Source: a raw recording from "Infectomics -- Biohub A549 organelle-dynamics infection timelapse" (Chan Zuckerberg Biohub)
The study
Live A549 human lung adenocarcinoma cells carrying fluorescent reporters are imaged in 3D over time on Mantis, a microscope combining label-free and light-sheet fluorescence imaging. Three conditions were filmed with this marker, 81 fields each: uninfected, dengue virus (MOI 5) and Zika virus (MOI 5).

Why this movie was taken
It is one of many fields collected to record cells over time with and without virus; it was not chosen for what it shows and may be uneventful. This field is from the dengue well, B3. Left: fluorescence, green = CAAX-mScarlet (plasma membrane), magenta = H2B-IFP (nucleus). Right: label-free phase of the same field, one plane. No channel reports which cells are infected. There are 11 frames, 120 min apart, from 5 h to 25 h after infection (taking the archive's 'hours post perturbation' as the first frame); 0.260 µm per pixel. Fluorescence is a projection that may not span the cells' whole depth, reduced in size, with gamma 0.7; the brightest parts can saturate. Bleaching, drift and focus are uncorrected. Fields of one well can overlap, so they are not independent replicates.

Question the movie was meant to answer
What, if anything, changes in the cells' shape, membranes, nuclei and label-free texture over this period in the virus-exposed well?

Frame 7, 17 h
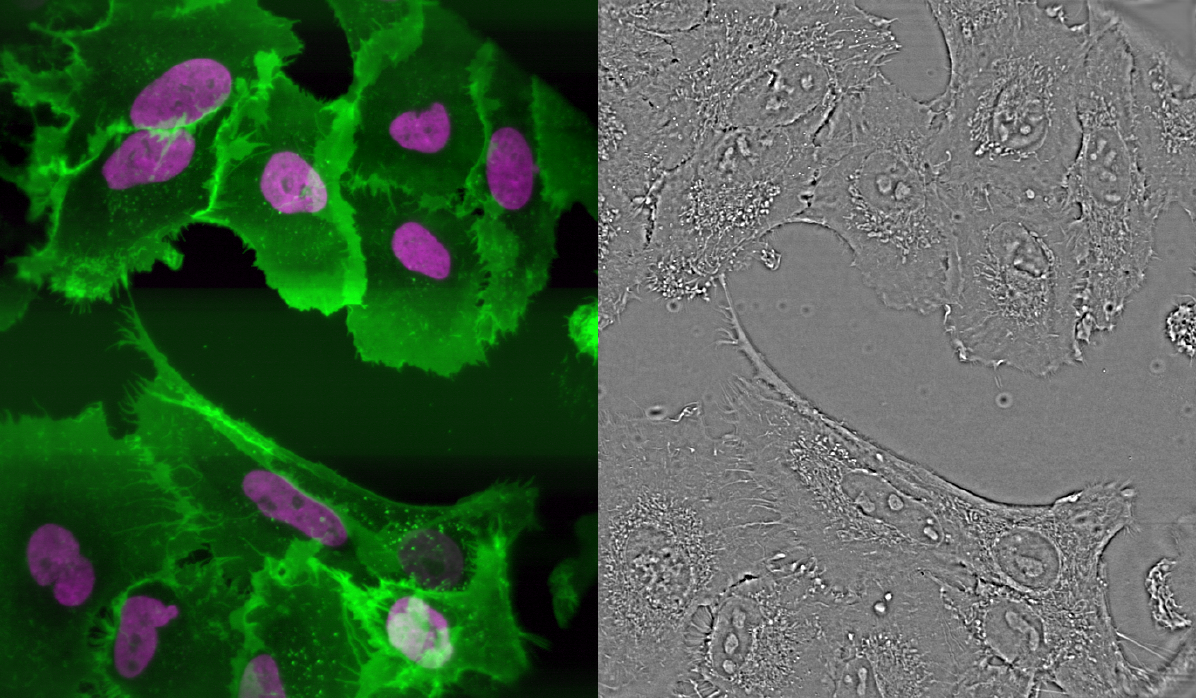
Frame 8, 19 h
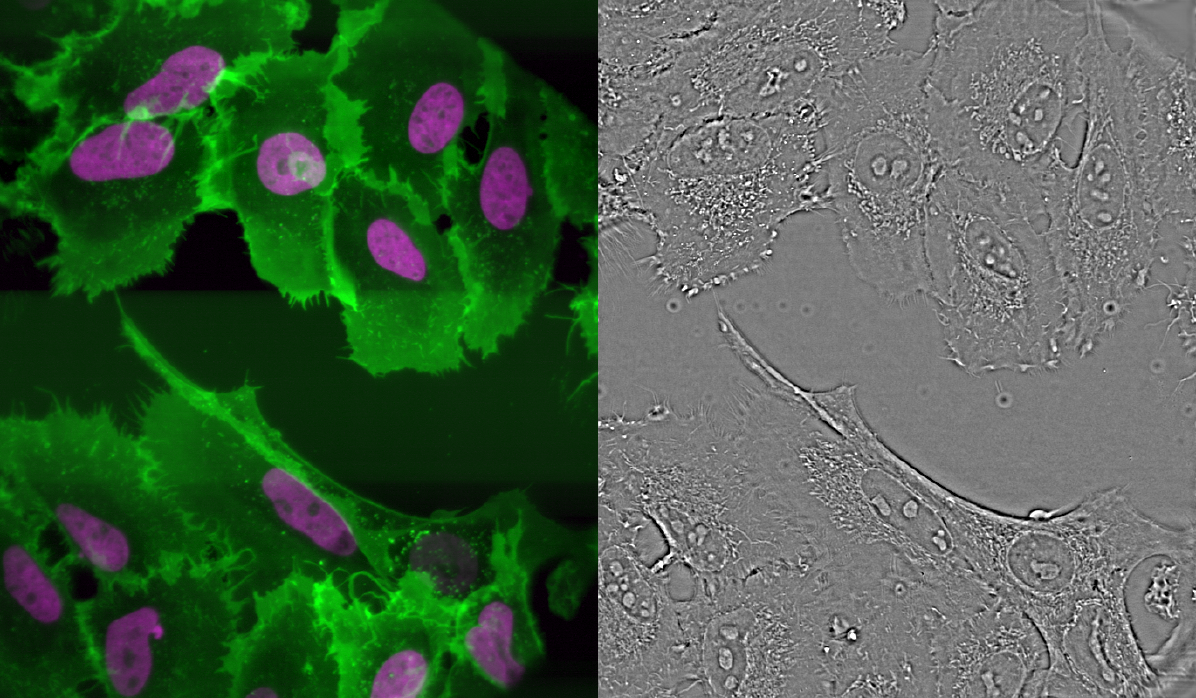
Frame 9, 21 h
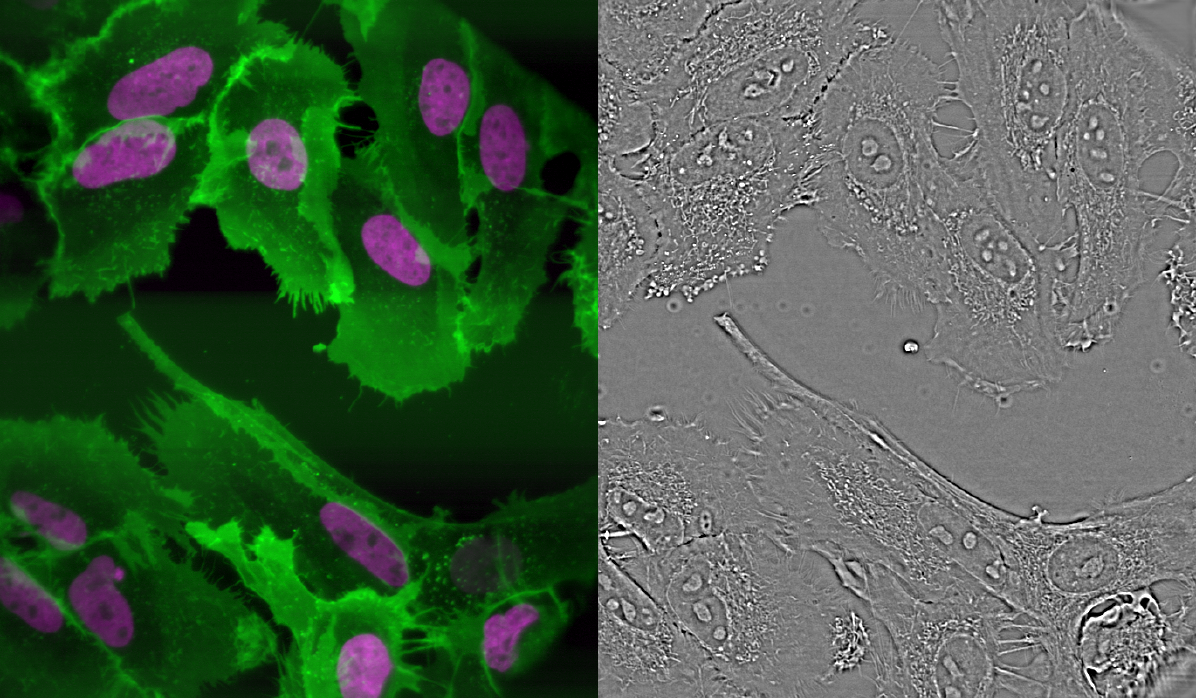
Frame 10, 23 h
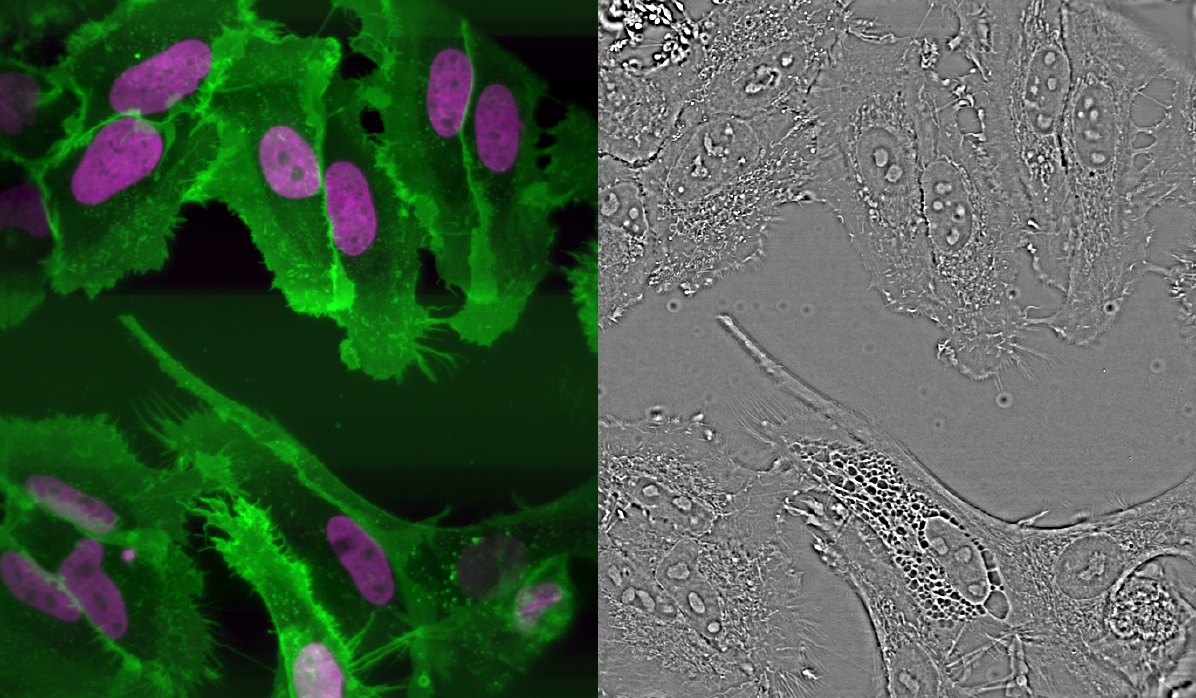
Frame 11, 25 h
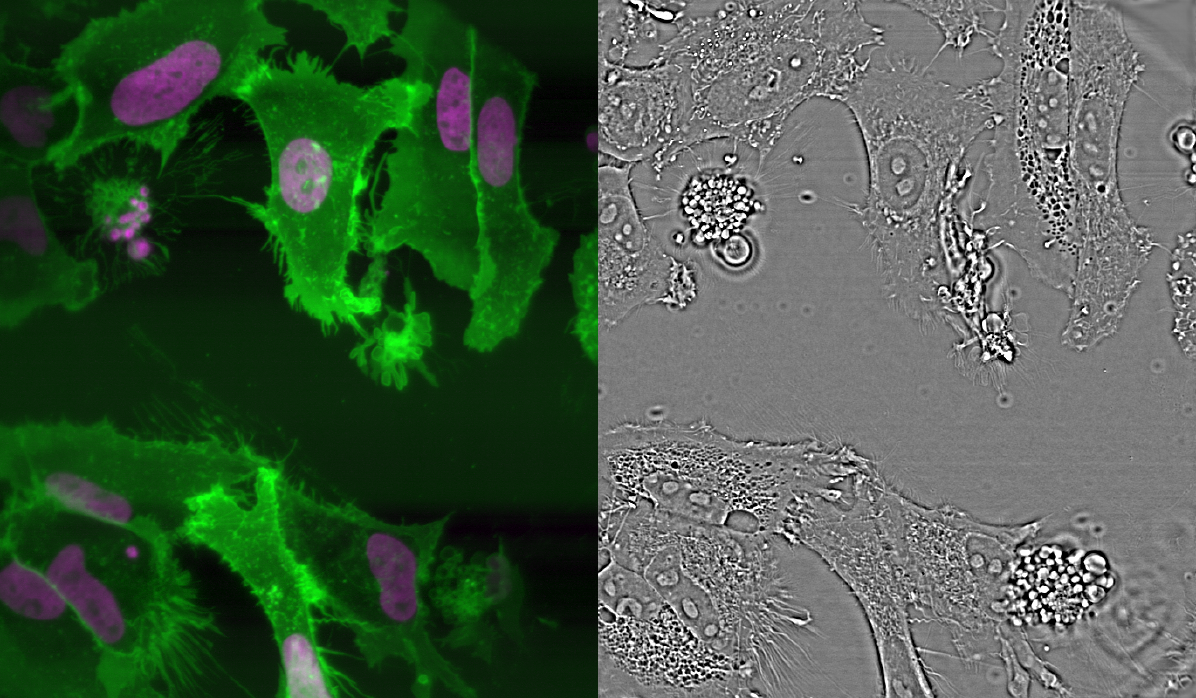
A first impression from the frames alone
Abrupt, late, cell-by-cell vacuolation around intact nuclei, without CAAX-outlined vacuole membranes. Seen: label-free phase shows a honeycomb of large vacuoles in one cell at 23 h and in three others at 25 h. Each was absent one frame earlier. Nuclei keep smooth outlines and nucleolar gaps, and CAAX-mScarlet does not clearly outline the vacuoles, while adjoining cells (bridging, budded, arm-bearing) are unaffected. Known: ER-derived vacuolation is described for Zika [PMC6971992], and dengue triggers ER stress signalling in A549 by about 24 h [PMC2045667]. Inference: swollen ER or mitochondria crossing a threshold in individual cells, with the mosaic reflecting different infection or stress loads. The three uninfected fields compared showed none, and another field of this dengue well did, but infection is unmarked and light or culture stress is open.

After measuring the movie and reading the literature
Some cells fill with vacuoles; one seemingly recovers
Late in a dengue-exposed well, six lung cells in two of three filmed fields abruptly filled with clear vacuoles; of the two that could be followed for another two hours, one appeared to lose them and the other filled further, and whether dengue caused it is untested.

What is untested comes first: nothing marks infection, ER, mitochondria or endosomes, there is one well per condition, and scoring was by eye and not blind. The cause is open.

The vacuoles are real. At 23 h one long cell carries a honeycomb of clear, bright-rimmed lumens around its nucleus; at 21 h its cytoplasm was finely granular. At 25 h three more cells look the same. In hand-placed windows, vacuole-scale contrast jumps two- to nearly fourfold between adjacent frames in three of the four, and rises more gradually in the fourth. Phase is one plane, not a projection, and neighbours and nucleoli in that plane stay sharp, so focus does not explain the vacuoles. The fluorescence is a projection, so it could hide CAAX-lined membranes; a weak correlation of 0.10 near zero shift leaves that open.

The first reader missed that the first cell seems to recover. At 25 h contrast beside its nucleus is 10.7, after 26.7 at 23 h and 7.0 at 21 h. Position and nucleoli support identity, and the corpse next to it goes with the neighbour's much dimmer nucleus. Against it, the nucleus moved 33 px, shrank and dimmed by 14% in that step, and vacuoles might lie outside the single plane.

A second field of the well shows two vacuolated cells; one was vacuolated at 23 h and more so at 25 h. So six cells in 2 of 3 dengue fields vacuolated, and of the two with a later frame, one cleared and one worsened. The third dengue field and two uninfected fields show none by eye; the Zika field has one ambiguous cell. My automatic detectors do not add a firm negative: one missed obvious cells, and another failed on the clearest cell and flagged two uninfected nuclei.

The likeliest explanation is swelling of ER or mitochondria in individual stressed cells. Dengue is a plausible trigger, but osmotic, light or culture stress in this well is nearly as likely, and recovery would favour it.

No paper comes with the record. The nearest paper opened, a review, already lists dengue as inducing vacuoles presumably from ER and treats infection-linked vacuolation as irreversible. Zika is described as making ER-derived vacuoles that end in death. Transient vacuolation is reported for BK polyomavirus (abstract). What is left as new is one cell's apparent clearing in 2 h. My searches were few and the main Zika time-lapse paper could not be opened. The test is filming many cells at 5-10 min intervals with organelle markers and staining the same cells for viral protein.

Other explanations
1. Osmotic, light or culture stress, or a late disturbance of this well, about 40%. For: changes fall between 21 and 25 h in two fields, one cell appears to recover, and transient vacuolation is classically osmotic. Against: not seen in two uninfected fields or in adjacent cells.
2. Endolysosomal or macropinocytic vacuoles, about 25-30% as compartment, whatever the trigger. For: such vacuoles can be reversible; weak CAAX correlation of 0.10. Against: no clear CAAX outline, but a projection could blur it.
3. Early cell death. For: corpses appear in the same frames and 1 of 2 followed cells got worse. Against: corpses at 25 h seem, by position, to come from cells without a honeycomb at 23 h; one vacuolated cell seems alive 2 h later.
4. Focus or reconstruction artefact, under 3% for the vacuoles: adjoining cells and nucleoli in the same plane stay sharp.
5. For the recovery: mistaken identity (about 15%), or vacuoles moved out of the single phase plane (about 10%).

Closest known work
Nearest opened: PMC5342458 (passages), review stating that dengue and West Nile viruses induce vacuoles presumably from ER, mechanism unknown; it describes infection-associated vacuolation as irreversible and transient vacuolation as mostly due to weak bases. Same: vacuolated cells after dengue exposure. Left as new: only the apparent clearing within 2 h, in one cell.
PMC6971992 (passages): review citing Monel 2017, ER-derived vacuoles in Zika-infected cells by time-lapse and EM, ending in paraptosis-like death; other virus, fatal outcome. Monel itself (PMC5470047) could not be opened.
PMC7508361 (passages): Zika-infected myoblasts with paraptosis-like vacuolation; other virus and cells.
PMC9640912 (keyword search in text): live ER reporter in dengue-infected cells; no match for vacuol, reversib, dilat or cell death.
PMC2045667 (abstract only): unfolded protein response in dengue-infected A549.
PMC11581322 (abstract only): BK polyomavirus causes transient vacuolation in a fraction of renal cells at very high dose, so virus-linked transient vacuolation is itself known for another virus.
PMC8121593 (abstract only): vacuolated monocytic phagocytes after dengue exposure.

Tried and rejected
Blob detector: weak separation. Strict clusters: specific but miss obvious cells. Nuclear-ring metric: failed its positive control and flagged 2 uninfected nuclei. Whole-field texture peaks: dominated by edges and debris. None is used as a negative. Not opened: uninfected B_2_004000, dengue B_3_003006 and B_3_002000. Monel 2017 unavailable.

